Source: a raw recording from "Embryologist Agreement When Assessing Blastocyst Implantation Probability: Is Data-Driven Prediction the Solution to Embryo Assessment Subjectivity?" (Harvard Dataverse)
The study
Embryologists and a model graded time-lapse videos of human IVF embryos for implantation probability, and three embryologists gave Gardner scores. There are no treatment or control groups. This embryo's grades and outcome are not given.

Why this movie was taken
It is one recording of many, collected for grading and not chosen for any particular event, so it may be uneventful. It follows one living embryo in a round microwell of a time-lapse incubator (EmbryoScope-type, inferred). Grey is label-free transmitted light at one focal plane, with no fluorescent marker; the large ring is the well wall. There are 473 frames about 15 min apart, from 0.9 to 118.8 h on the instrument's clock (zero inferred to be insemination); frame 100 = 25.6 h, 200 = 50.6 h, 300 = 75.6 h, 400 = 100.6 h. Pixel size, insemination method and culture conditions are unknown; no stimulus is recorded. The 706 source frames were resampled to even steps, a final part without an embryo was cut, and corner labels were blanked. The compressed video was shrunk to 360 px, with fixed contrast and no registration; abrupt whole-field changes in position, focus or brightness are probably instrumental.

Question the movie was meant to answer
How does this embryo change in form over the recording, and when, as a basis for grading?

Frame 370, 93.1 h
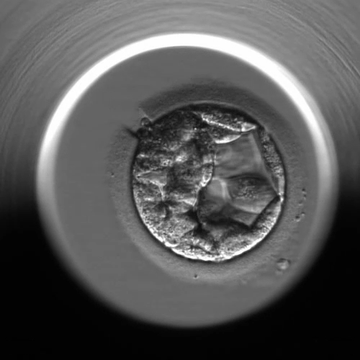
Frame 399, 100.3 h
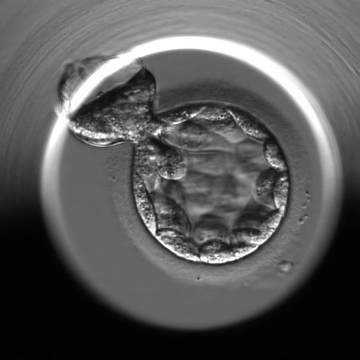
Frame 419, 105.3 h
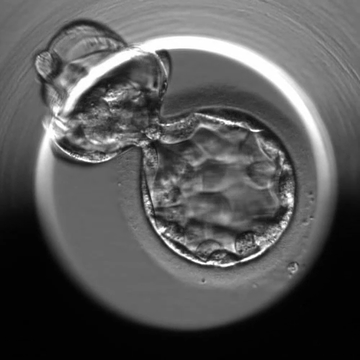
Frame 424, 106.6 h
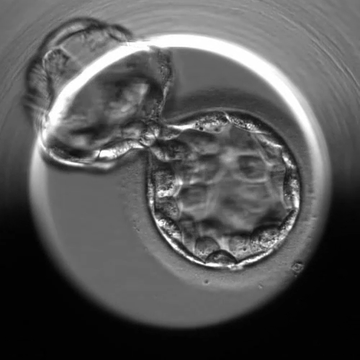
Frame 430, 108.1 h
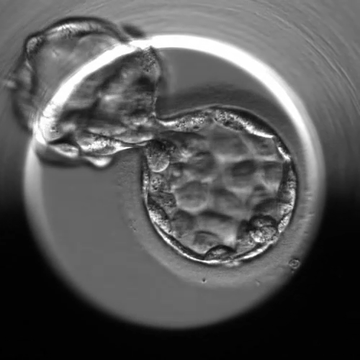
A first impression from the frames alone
A bulky cell mass, possibly the inner cell mass, seems to pass through a channel narrower than itself in about two hours. Seen: at 98.6 h the hernia is hollow and a large cell cluster lies just inside the channel. By 100.3 h the inner cluster has shrunk to a few lobes and a dense granular wedge fills the base of the hernia. By 118.1-118.8 h a compact oval mass sits in the hernia, and no second compact mass is visible inside the zona in this plane. Inference: most of the inner cell mass moved out early and kept or regained its cohesion, although the mass seen at the end is several times wider than the channel. This bears on whether a small artificial opening beside the embryonic pole could split the inner cell mass. The link between the early cluster and the late oval passes through many blurred frames.

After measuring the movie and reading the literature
Inner cell mass squeezes out through zona hole
In one human embryo, a clump of cells that is probably the inner cell mass (which normally forms the fetus) moved out over about two to three hours through a hole in the egg coat about half its width, and one compact clump was later seen outside, an event of a kind already described in IVF embryos.

No lineage marker, focal stack or cell count exists for this embryo, so the mass is called inner cell mass from its form and position alone. What follows is one event in one embryo.

A slit appears in the zona between 68.8 and 69.1 h, probably a laser opening (inferred), beside what becomes the embryonic pole. After a collapse near 95 h the blastocyst re-expands and a hollow bubble of trophectoderm emerges. At 391-392 a granular mass of about 76 x 56 px sits inside the opening. A wedge then grows at the hernia base while the inner mass shrinks to a few lobes by 398-400.

The movement is real. From 392 to 405, five of five patches of the mass moved toward the neck in 13 of 13 intervals, 15-21 px in all. Only 2 of 12 discs round the embryo wall, those by the neck, moved outward by 18-20 px; the other ten moved at most 3.8 px. General expansion, drift or focus would not do this. Shrinking the video and one focal plane could hide cells, but could not produce such local flow. Time resampling could at most shift events by about a frame (inference).

Transit was not confined to two hours or complete at its end. Flow toward the neck began by 384 and reversed at 406-407 and 409-410. A tracked round cell came within 30 px of the neck centre but was still inside at 406, and lobes remain there to 413. Some inner-lineage cells may have been left behind.

The neck is about 30 px, so the mass was about 1.9 times wider; the slit was about 10 px when made. The final oval, 83 x 43 px, is 1.4-2.8 times the neck, not 'several times'.

A dense body stays visible in the hernia, looser and lobed at 417-421, then blurred with a stalk to the neck at 443-449, and refocuses as an oval by 468-473. The weakest step is 456-459, when the embryo shifts and the hernia partly collapses. No second compact mass is seen inside, even with the upper surface in focus at 466-470. 'Regained' cohesion fits better than 'kept'. What drove the mass out is untested.

Three other movies had no opening in sampled frames and cannot test it. The record is silent; the paper was not available. The nearest opened source is a review describing human time-lapse of the same passage, there with splitting. Clinics already class embryos with the mass in or outside a laser hole, and mouse time-lapse shows the same near-site hatching. What is left as new is one measured example without a visible split.

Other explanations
1. The wedge is folded or tilted trophectoderm, inner cell mass staying inside out of plane. For: single plane, no label, flat cavity face. Against: the mass itself moves to the neck and a compact oval is outside at the end. About 10%.
2. Some inner-lineage cells left inside. For: the tracked cell is still inside at 406, lobes at 404-413, rounded cells by the neck at 443-457. Against: no second compact mass seen; the cells may be trophectoderm. About 35%, compatible with bulk exit; a real second inner cell mass about 5%.
3. The final oval is not the early mass. Weak step 456-459. About 8%.
4. Drift, focus, resampling or general expansion made the transit. 10 of 12 wall discs moved at most 3.8 px outward against 18-20 px by the neck. Below 2%.

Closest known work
Nearest opened: PMC11532623, a review describing Sutherland et al. 2019, human time-lapse in which an inner cell mass near the hatching point passed through the hole and divided. Same: human, live, passage through a small opening. Differs: it split; here one compact mass is seen. The original was not opened.
PMC5383253 (opened): mouse time-lapse, 8-shaped hatching; inner cell mass in the outside part in 42 of 59 near-site embryos; Oct3/4-positive cells opposite the hatching site after outside collapse (two embryos). Differs: mouse, stained.
PMC5760060 (opened): human, 25-30 um laser hole on day 3; inner cell mass trapped in, inside or outside the opening; trapping did not raise twinning. Differs: static classes.
PMC13025827 (opened): human, day-4 laser opening; inner cell mass at the opening or atop the outside part in 21, outside at the side in 16, of 560 cycles. Differs: static.
PMC4682972 (opened): mouse, signs of inner cell mass splitting 12.5% in 8-shaped versus 1.9% in U-shaped hatching.
PMC7015891 (abstract only): mouse hatching site and inner cell mass.
Left as new: only this embryo's numbers and its spread-then-compact sequence without a visible split.

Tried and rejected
Texture area as a measure of transfer: noisy, with the inner value rising again at 407-408, so not relied on. Outline area as conserved volume: the wedge exceeds the source mass, so not claimed. Drift or general expansion as cause: rejected by 10 of 12 wall discs and the injected-shift control. Repeated frames: none over 385-472. Replication: 0 of 3 movies with an opening in sampled frames. Primary human time-lapse paper: not found in open searches.

